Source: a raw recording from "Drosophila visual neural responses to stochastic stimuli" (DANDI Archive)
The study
The authors alter ion channel expression in single neuron types of the fly motion-detection circuit and ask how the timing of excitatory and inhibitory inputs relates to the speed tuning of the direction-selective T4 and T5 cells. Tm3 is an excitatory medulla input to T4.

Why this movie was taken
It is one of many recordings of Tm3 voltage in control and manipulated flies, and was not chosen for what it shows. A living female fly with RNAi against the calcium channel cacophony in Tm3 was imaged by two-photon microscopy (930 nm) in the optic lobe. Tm3 carries ArcLight, a voltage indicator that dims slightly on depolarisation. One greyscale panel shows fluorescence. The session used visual stimuli, but those shown in this clip, and their times, are not stored. The clip is raw frames 5321-6100 of 8498, four averaged per frame (about 0.31 s), 0-59.69 s at the stated 13 Hz (a header says 3 Hz, taken as an error). Averaging hides fast signals, and voltage changes may be too small to see. Frames appear already motion-corrected, so jumps or black margins are possible; stripes or uniform flicker are probably stray stimulus light. Smoothing 1 px, fixed contrast, scale unknown; orientation may be rotated or mirrored.

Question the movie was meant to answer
How does the membrane voltage of Tm3 neurons with cacophony RNAi behave over time during a session of visual stimulation?

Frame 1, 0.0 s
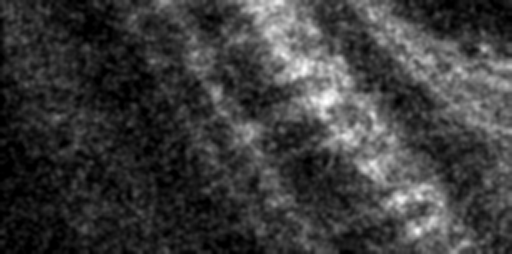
Tm3 neurons are columnar cells, repeated about once or more per visual column, that carry brightness-increase (ON) signals through the medulla. From other work, L1 releases less glutamate when light rises, which relieves inhibition on Tm3; Tm3 depolarises and releases acetylcholine onto T4 dendrites in medulla layer 10. Cacophony is the Cav2-type channel that normally couples depolarisation to vesicle release and may also shape the voltage waveform. Its knockdown here asks whether losing some calcium current alters Tm3's membrane response, and so the timing of the excitation T4 compares with its inhibitory inputs.

ArcLight sits in the membrane, so neuropil packed with fine Tm3 branches shines most. The labelled arbors form roughly parallel strata: a broad, bright, clumped band, a fainter, thinner band alongside it, and another labelled region beyond a dark gap. These are probably different arbor layers, with the gaps crossed by sparse neurites; which is M1, M5 or M9–10 cannot be assigned without orientation. The clumps may be arbors of neighbouring columns.

The neurons retain layered arbors despite the RNAi. One frame gives no resting voltage: brightness mixes ArcLight expression, membrane density and potential, so only change over time will inform.

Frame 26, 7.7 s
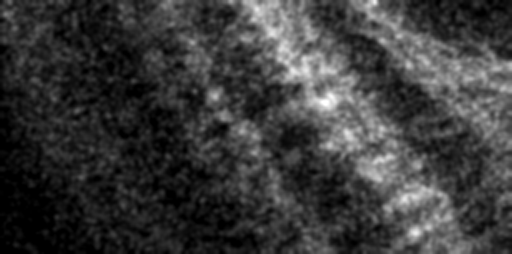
Tm3 cells in some columns probably depolarise briefly near 4.3 s. From the upper end of the layers to just past the central arbor, the broad layer and the fainter layer beside it dim together, to about 7-9% below their level just before, and are back near their mean by 5.8 s. The strands beyond the other gap dip less, and the columns toward the lower end change by only about 2%. ArcLight dims on depolarisation, and arbors of the same columns in two layers should share a voltage change, since one Tm3 cell links them. A light increment would act this way: in other work Tm3 depolarises selectively to ON (PMC6845231). The stimulus is not stored, however, and the sharpness of the arbors also drops at this moment, so a brief loss of focus could add to the dimming. One event cannot decide.

The clumps of the broad layer also change in fine shape: one is compact from 1.2 to 3.7 s, looks like part of a ring at 6.5 s, and is compact again at 7.7 s. Such outlines do not carry over from one 0.31 s average to the next, so they are mostly photon noise and not remodelling of neurites.

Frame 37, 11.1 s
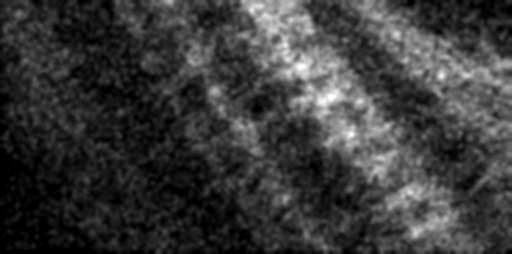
Tm3 columns now behave differently along the layers. In the columns toward the upper end, ArcLight stays within about 4-5% of its mean from 7.7 to 11.1 s, so any voltage change there is small. In those toward the lower end, the broad layer and the fainter layer both dim gradually, from roughly 5% above their mean near 7 s to about 4% below it by 11 s. Tm3 cells are retinotopic, so neighbouring sets of columns can follow different parts of a scene, and a slow dimming is the direction expected if the lower set depolarised. It is too slow and smooth for a simple transient ON response, though, and a slow tilt or drift of the tissue could do the same, so its cause is open.

The main clumps keep their order and spacing. The fainter layer resolves into separate beads at 9.8 s, a more continuous strand at 10.5 s and beads again at 11.1 s; the quick reversal argues against growth and fits photon noise on fine, varicose Tm3 neurites.

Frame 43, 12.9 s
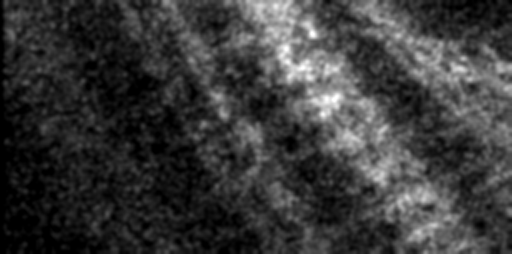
Tm3 cells show only small changes from 11.1 to 12.9 s. The columns toward the lower end stay about 4% dimmer than their mean, and those toward the upper end dip by about 3-4% near 12.3 s and are back by 12.9 s. The dip is deepest in the strands beyond the other gap, about 9% at 12.6 s, while the two layers hardly share it by then, unlike the event at 4.3 s. A voltage change in one set of cells should appear in all their parts, so this one is weaker evidence for depolarisation.

The tissue was also being realigned: a blank margin left by motion correction lines one edge at 12.3, 12.6 and 12.9 s, at the same time as the dip. Brain movement may therefore cause part of it. A thin oblique streak in the dark gap at 11.1 s lies nearer its lower clump at 11.4 s and is lost by 11.7 s; a voltage signal would not shift position like this, so it may be a faint neurite crossing between layers, seen near the noise level.

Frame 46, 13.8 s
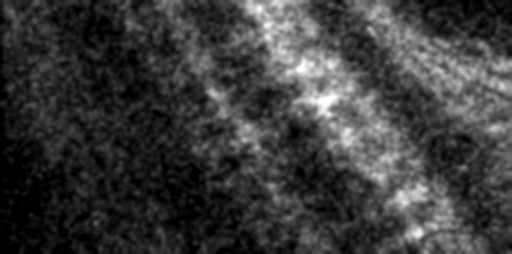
Tm3 cells in the columns toward the upper end brighten together from 12.9 to 13.8 s, reaching about 5-6% above their mean in the broad layer and the strands and about 10% above in the fainter layer. Shared brightening is the direction ArcLight takes when cells hyperpolarise, as Tm3 should when light falls and L1 releases more glutamate. Noise in one frame averaged over these columns is only about 2%, so this shared rise is larger than flicker, although a change of focus is not excluded. The lower columns return from about 4% below their mean to near it.

Cacophony reduction could affect such signals at more than one level. In other fly neurons this channel carries currents activated at low as well as high voltage (PMC11828482), so its loss need not spare the resting potential, and nothing here separates that from normal Tm3 behaviour. At one end of the broad layer the paired arbors look like an arc at 13.5 s and two clumps at 13.8 s, which is mostly noise around two real arbors. Fine parallel streaks in the region beyond the dark gap may be neurites.

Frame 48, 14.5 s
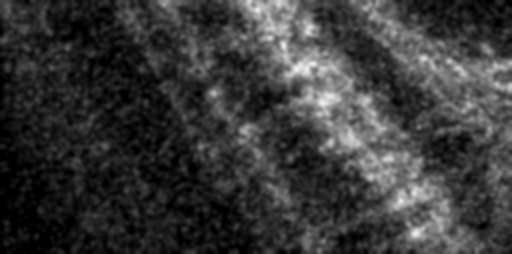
Tm3 cells in the columns toward the upper end probably depolarise again at 14.5 s. Their ArcLight falls from about 6% above the mean at 13.8 s to about 6% below it at 14.5 s, and the fall is shared by the broad layer, the fainter layer and the strands beyond the other gap, while the columns toward the lower end do not dim. The softening of the central arbor is part of this shared fall and not flicker of one clump. It comes ten seconds after the similar dip at 4.3 s and involves the same columns. That timing suggests a repeating light step, to which these retinotopic cells respond in one part of the visual field, although stimulus times are missing and a focus change locked to the same cycle could contribute.

A thin process runs from the lower clump across the dark gap toward the fainter layer at 14.2 s and is still faintly there at 14.5 s. It crosses at a steep angle to the layers, as expected of a Tm3 trunk, which links a column's arbors in successive medulla layers.

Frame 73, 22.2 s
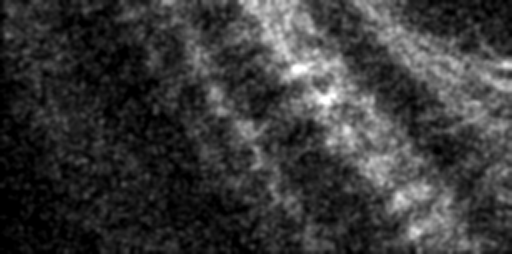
Tm3 cells toward the upper end stay dim after 14.5 s and recover gradually, so the change was not confined to one frame. Their ArcLight is lowest at 14.8 s, about 8% below the mean, still about 4% below at 16.0 s, and back near the mean by 17 s. That would fit a depolarisation that decays over about two seconds, slower than a brief transient and therefore visible even in 0.31 s averages. In other work Mi1, Tm3's partner in driving T4, shows a calcium response to a light step that relaxes to a plateau within 2 s (PMC6845231). Calcium is not voltage, so the match is only suggestive.

The columns toward the lower end do not share this dip; they hold near their mean to 18 s and then dim by about 3-5% from 19 to 22 s, while the upper ones brighten by about 4-5% at 20.3 and 21.8 s. Different sets of columns thus follow different time courses. Along the broad layer, the clumps keep their order and fairly even spacing, which supports the guess that they are Tm3 arbors of neighbouring columns, and the pair at the lower end keeps a darker gap between its members.

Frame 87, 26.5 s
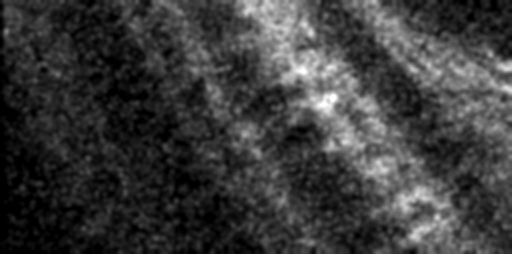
Tm3 cells toward the upper end show only a weak, brief dip at 24.6-24.9 s, about 4% below their level just before and near the single-frame noise. It falls ten seconds after the dip at 14.5 s, so it may be the same response in a weaker form, but alone it would not count as one. It is deepest in the fainter layer, about 7% below its mean at 24.9 s, and is gone by 25.2 s. The columns toward the lower end do the opposite: they brighten from about 5% below their mean at 22 s to about 2-4% above it at 24-25 s, a slow, shared change that could be hyperpolarisation or tissue drift.

The separate changes of outline in the central arbor and its neighbour, which sharpen and soften from frame to frame, are mostly photon noise. The lower pair again shows a darker gap at 26.5 s. A very faint strand also runs alongside the fainter layer, on its side away from the broad one, at 25.8 and 26.5 s; it is probably another sparse Tm3 arbor layer.

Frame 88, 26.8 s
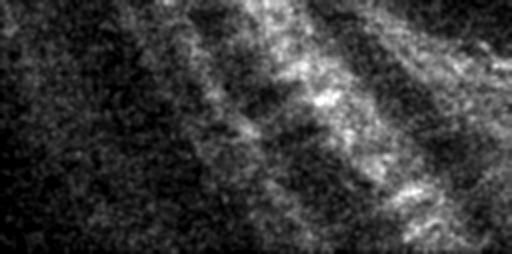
Tm3 cells show no layer-wide voltage change over this single 0.3 s step: the broad layer and its neighbours keep about the same overall brightness. The central arbor and the one near the layer's lower end look a little brighter and more compact. ArcLight brightens on hyperpolarisation and could follow such a change within 0.3 s, but the outlines change too, and the difference is no larger than earlier flicker, so photon noise is the safer reading.

At the lower end, the arbors that looked like an arc at 26.5 s now appear as two oblique bars with a darker gap still between them. This fits two bundles of Tm3 branches, probably neighbouring arbors, flanking weakly labelled tissue.

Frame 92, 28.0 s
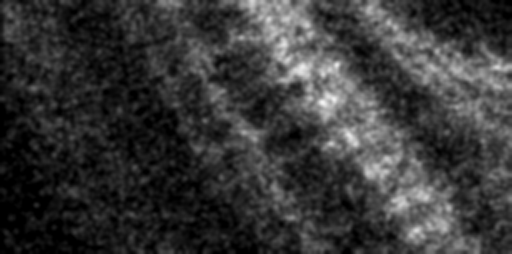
Tm3 cells dim suddenly between 27.7 and 28.0 s, which may be another brief depolarisation. Across the columns toward the upper end, ArcLight drops from about 3% above its mean to about 7% below, in the broad layer, the fainter layer and the strands beyond the other gap alike, so the softening of the central arbor is one part of a much wider change. The columns toward the lower end also dim, by about 4%. The event comes only 3.4 s after the weak dip at 24.6 s, outside the ten-second rhythm, and spreads further along the layers. It could be a response to another stimulus event, spontaneous activity, or movement of the whole brain; nothing here decides.

A faint, thin process crosses the dark gap at 27.1 s, running from near the central arbor toward a bead in the fainter layer, with a hint of it again at 27.7 s. It is probably a sparse Tm3 neurite linking the two layers, as columnar trunks would.

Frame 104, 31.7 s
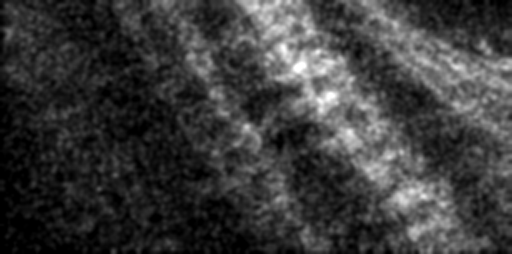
Tm3 cells recover quickly from the dip at 28.0 s: their ArcLight is still about 6% low at 28.3 s and near its mean by 28.9 s, so a depolarisation, if that is what it was, lasted well under a second. The columns toward the upper end then brighten slowly, to about 4-6% above their mean near 31.7 s, in the broad and fainter layers and the strands alike. A slow, shared rise is what gradual hyperpolarisation would give in ArcLight, although a slow change of focus could imitate it. The lower columns stay near their mean.

At 31.7 s a faint bridge again spans the dark gap between the central arbor and a bead in the fainter layer, where a process appeared at 27.1 s, which supports a real linking neurite. Beyond the other gap, fine parallel streaks run lengthwise at 29.8 and 31.7 s. I earlier allowed only that such streaks might be neurites; their recurrence favours bundled Tm3 neurites, though which part of the cells they belong to is unclear.

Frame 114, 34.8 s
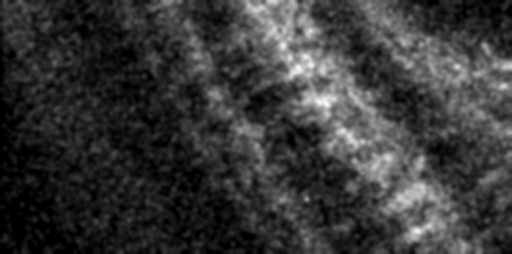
Tm3 cells toward the upper end probably depolarise at 34.8 s, again on the ten-second rhythm of the dips at 4.3, 14.5 and, weakly, 24.6 s. Their ArcLight is about 3-7% above its mean for most of 31.7-34.5 s and then falls within one frame to about 6% below. All three labelled regions take part, the strands beyond the other gap most strongly, at about 10% below their mean. The columns toward the lower end do not change. The same cells dimming on the same rhythm favours a response to a repeating light step over chance or a passing movement, although it could still include a focus change tied to that cycle. Being the direction of depolarisation, it would fit an ON step.

The faint bridge from the central arbor toward the fainter layer is suggested at 32.6 and 33.2 s, then becomes hard to follow. The lengthwise streaks give way to a grainier texture by 34.8 s, as expected when these neurites dim and the photon noise weighs more.

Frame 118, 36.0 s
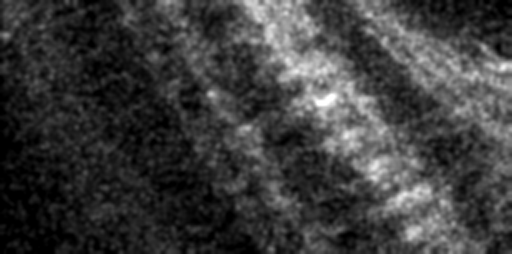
Tm3 cells toward the upper end recover fast from the dip at 34.8 s. Their ArcLight is about 7% below its mean at 35.1 s, 2% below at 35.4 s and about 5% above by 36.0 s, so this depolarisation, if it is one, lasted under a second, against roughly two seconds after 14.5 s. If the stimulus was the same each time, the cells' response varied from one repeat to the next, or noise and movement changed its apparent length. In the fainter layer the recovery is smaller. The columns toward the lower end brighten by several percent from 35.7 s.

The short, bright curved bar in the central arbor at 36.0 s and the streak in its neighbour at 35.7 s are narrow changes of outline on top of this shared recovery, and are probably noise; an arbor this small is nearly equipotential, so its branches should brighten together. Beyond the other gap, the lengthwise streaks return from 35.4 s, as the whole bundle brightens again, which again supports bundled Tm3 neurites there.

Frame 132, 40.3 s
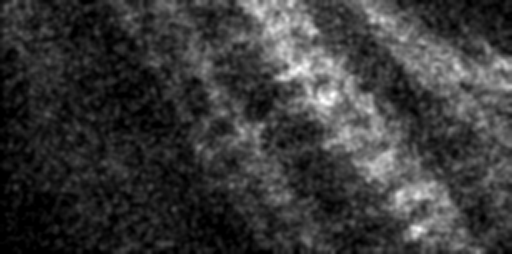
Tm3 cells toward the upper end keep their mean membrane potential from about 36.3 to 40.3 s, once the rebound at 36.0 s is over: their ArcLight stays within about 3% of its mean. This quiet stretch between the rhythmic dips shows that those dips stand out from ordinary noise. The columns toward the lower end fade slowly from about 4% above their mean near 37 s to 2% below by 40 s, a drift with no sharp onset.

The lower-end arbors enclose a dark centre at 38.2 s, part into two bars at 38.8 s, and enclose it again by 40.3 s. This supports branches on either side of a weakly labelled core. From other work, medulla columns are shared by many cell types, and L1 terminals overlap Tm3 arbors in M1 and M5, so unlabelled partners could fill such a core, though that is a guess here. Tm3 arbors also spread across columns and overlap, so a clump need not be one cell.

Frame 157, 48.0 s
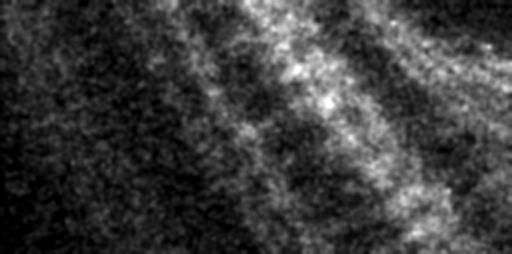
Tm3 cells toward the upper end probably depolarise again at 44.9 s, ten seconds after the dip at 34.8 s. Their ArcLight drops to about 10% below its mean, stays 4-8% below until 46.8 s, and is back above the mean by 48.0 s. The broad layer, the fainter layer and the strands beyond the other gap dim together, while the columns toward the lower end keep their level. This is a sustained response, longer than the one at 34.8 s and more like that at 14.5 s. The confinement to one set of columns fits retinotopic cells of which only some see the change in light, although regional focus or tissue movement could also be uneven. Fine arbor detail falls somewhat more than brightness, so a focus change may contribute.

The gap between the broad and fainter layers is divided into dark pockets by faint crossings. One, toward the upper end, is visible at 44.3, 46.8 and 48.0 s, and another, at 48.0 s, reaches toward the bright bead of the fainter layer, as repeated columnar Tm3 trunks would. The faint strand beyond the fainter layer also returns at 42.8 and 44.3 s, making real sparse branches there more likely.

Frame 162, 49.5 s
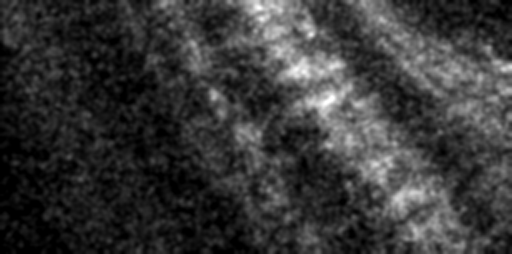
Tm3 cells dim briefly but widely from 48.9 to 49.5 s. In the columns toward the upper end ArcLight falls from about 4% above its mean at 48.3-48.6 s to 5-6% below it at 49.2-49.5 s, and the columns toward the lower end dim by about as much. The softening of the central arbor at 49.2 s belongs to this wider change. Depolarisation would dim ArcLight, but this event is off the ten-second rhythm and involves the lower columns that the rhythmic dips spare, as the event at 28.0 s partly did. It is therefore less easily read as the same visual response, and movement of the whole brain is a serious alternative.

By 49.5 s the central arbor and its neighbour toward the upper end form two bars across the layer with a darker gap between them, much like the pair at the lower end. The similarity supports repeated Tm3 arbors separated by weakly labelled tissue. The crossing toward the upper end of the dark gap reappears at 48.6 s, which strengthens the case for a real linking neurite there.

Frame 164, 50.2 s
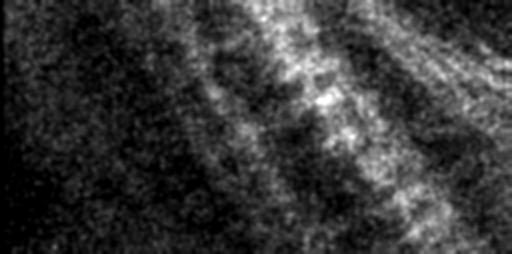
Tm3 cells return to about 2% above their mean at 49.8-50.2 s, so the dimming that began at 48.9 s lasted about a second. A blank motion-correction margin lines one edge at 49.8 and 50.2 s, which shows the tissue being realigned just as the brightness recovers. That makes brain movement a stronger rival to depolarisation for this wide, off-rhythm event, without proving it. The tightening of the central arbor into a bright spot is no larger than frame noise.

The gap between the central arbor and its upper neighbour looks like a small dark hole at 50.2 s, with labelled branches on both sides. Averaged over the frames so far, this gap is about half as bright as the arbors flanking it and stays in the same place, so weakly labelled tissue really separates them, with some branches probably linking the two sides.

A curved, thin process links the central arbor to a bead in the fainter layer at 49.8 s and fades by 50.2 s, again supporting a linking neurite there. Beyond the other gap, the lengthwise streaks sharpen, consistent with bundled neurites.

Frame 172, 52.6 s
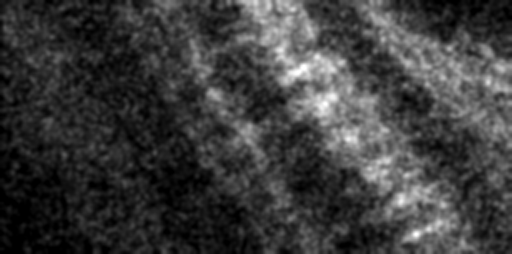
Tm3 cells toward the upper end are on average slightly brighter from 50.2 to 52.6 s, up to about 4-7% above their mean at 51.1-52.0 s and 2% above at 52.6 s. Mild, shared brightening is the direction of hyperpolarisation and resembles the bright stretch before the dip at 34.8 s, but it is uneven from frame to frame and small against noise. The columns toward the lower end stay close to their mean.

The central arbor softens a little at 52.6 s and its upper neighbour is a bright spot at 51.1-51.4 s, diffuse at 52.3 s and a bar again at 52.6 s. These rapid reversals of outline are mostly photon noise. The small hole between them is less clear in single frames from 51.4 s, as noise fills or empties so narrow a gap. The lower-end pair shows its gap more readily: its branches flank a darker centre in several frames, and one ends as a sharp streak at 52.6 s. Weakly labelled tissue thus separates neighbouring Tm3 arbors at more than one place along the layer.

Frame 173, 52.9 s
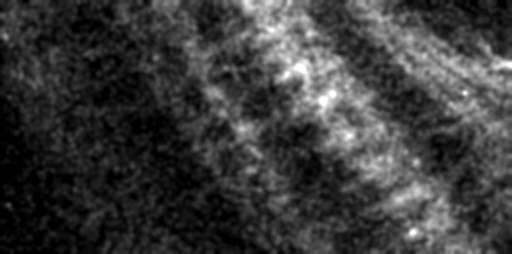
Tm3 cells toward the upper end brighten for this one frame, by about 5% in the broad layer and about 10% in the strands beyond the other gap, while the fainter layer and the lower columns hardly change. Hyperpolarisation would brighten ArcLight, but a voltage change should reach the fainter layer of the same columns too, so noise or a small change of focus is likelier. In the strands, fine lengthwise streaks sharpen and a short, very bright segment and an isolated bright point appear; the point could be noise alone.

A faint labelled bridge crosses that gap, dividing it into two dark pockets. It is broad and diffuse at 52.6 s and narrower at 52.9 s, so a neurite linking the broad layer to the region beyond is likely. At the lower end, the sharp streak becomes a round spot, but a darker gap still separates it from the neighbouring arbor, consistent with the lasting gap in labelling there.

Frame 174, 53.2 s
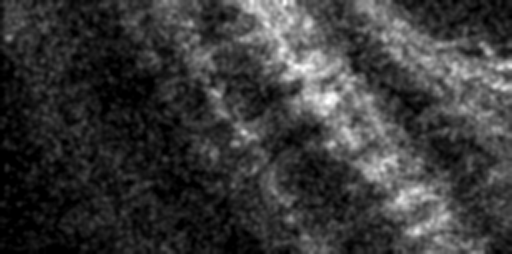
Tm3 cells toward the upper end lose the extra brightness of the previous frame: by 53.2 s the broad layer is again about 2% above its mean and the strands about 4% above, and the fainter layer falls from about 7% above to its mean. A one-frame rise and fall of this size is not enough to claim a voltage change. In the broad layer, the central arbor's paired bright spots merge into a wider patch and its upper neighbour changes from an arch to an irregular bar, which is again mostly noise.

A thin, curved line appears at the lower end of the fainter layer, bordering a dark pocket. It may be an edge of Tm3 branches skirting unlabelled tissue, but it is no stronger than chance patterns in other frames, so it should not be counted as a neurite. Beyond the other gap, the isolated bright point is gone, so it was probably noise, while the short bright segment gives way to several strands. The lower-end arbors again enclose a darker centre, supporting the lasting labelling gap there.

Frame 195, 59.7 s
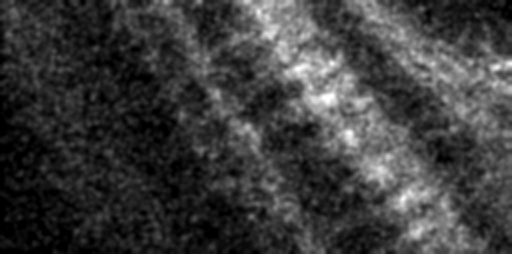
Tm3 cells toward the upper end probably depolarise once more at 54.8-55.7 s, ten seconds after the event at 44.9 s. Their ArcLight falls from about 6% above its mean at 54.5 s to about 9% below at 55.1 s, then recovers to near the mean by 56.3 s. The central arbor and its upper neighbour soften within a change shared by the broad layer, the fainter layer and the strands, while the lower columns stay within about 3%. Over the minute, clear dips start at 4.3, 14.5, 34.8, 44.9 and 54.8-55.1 s, with a weak one at 24.6 s, so these cells follow a rhythm of about ten seconds. A repeating light step exciting part of the retinotopic array explains this best, although a focus change locked to it may contribute. Between 56.3 and 59.7 s the signal climbs back, reaching about 6% above the mean at 59.4 s.

By 59.7 s the broad layer resolves into a row of fairly evenly spaced clumps, which supports repeated columnar Tm3 arbors, though a clump need not be one cell. Tm3 cells with cacophony RNAi thus keep layered arbors and probably some light response. Without stimulus times or matched controls, the clip cannot show whether its size or timing is altered.

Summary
Tm3 neurons carry ON signals through the medulla. In other work, a light increment lowers glutamate release from L1, Tm3 depolarises (PMC6845231), and its acetylcholine excites T4 (PMC5435463). Cacophony couples depolarisation to release and may shape the voltage waveform, so its knockdown could alter the timing of T4's excitation.

Here the Tm3 arbors form a broad, clumped layer, a fainter beaded layer beside it and a bundle of strands beyond another gap. In the columns toward the upper end, all three dim together, as ArcLight would if the cells depolarised. Clear dips begin at 4.3, 14.5, 34.8, 44.9 and 54.8-55.1 s, with a weak one at 24.6 s, a rhythm of about 10 s. Brightness falls by about 7-10% in the clear dips, within a frame or two, and recovers over roughly 0.6 to 2.5 s. Columns toward the lower end do not share the rhythmic dips and drift slowly by a few percent. Two further dips, at 28.0 and 48.9 s, are off the rhythm and reach the lower columns. Bleaching over the minute is about 1%. The changing outlines of single clumps are mostly photon noise.

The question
The movie answers the question in part. With cacophony RNAi, Tm3 cells in some columns probably depolarise about every 10 s and show no lasting voltage shift over the minute. The link to light is inferred: stimulus times are not stored. Three other flies of the dataset, one of them a control, also show a cycle of about 10 s, which points to a shared stimulus and not to chance. A 10 s cycle would suit 5 s flashes, as used for Tm3 in other work (PMC6845231), but that is a guess. The dark tissue does not follow the cycle, so stray light is unlikely to explain it. Movement locked to the stimulus could contribute: arbor detail fades a little more than brightness in some dips, and motion-correction margins appear in 27 of 195 frames, including just after the 48.9 s dip. The effect of losing cacophony cannot be judged, because fields and layers differ between flies and 0.31 s averages hide the fast rise and peak.

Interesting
1. Only some columns dim on the 10 s rhythm, in both layers and in the strands (14.5, 34.8, 44.9, 55.1 s). They may be Tm3 cells whose receptive fields lie on the stimulus screen, with the rest outside it or receiving surround inhibition. I am fairly sure of the rhythm, less of the cause. Map receptive fields with small flashes and log stimulus times; a voltage-insensitive membrane marker would reveal movement.

2. The broad layer is a row of about seven clumps at nearly even spacing, with lasting darker gaps between neighbours, and thin processes cross steeply to the fainter layer in fixed places (14.2, 27.1, 44.3, 49.8 s). These are probably columnar Tm3 arbors and their trunks. I am confident that the pattern is real, less that each clump is one cell. Label single Tm3 cells in a depth stack.

3. Beyond the other gap, strands run lengthwise (13.8, 31.7, 36.0, 52.9 s), and thin processes cross the gap from the broad layer to join them. They may be Tm3 axons leaving the medulla for the lobula, which would make the broad layer the proximal M9-10 arbors, with cell body fibres as the alternative. That they are fibres is nearly certain; their identity is a guess. Trace them to cell bodies or lobula, and add a presynaptic marker.

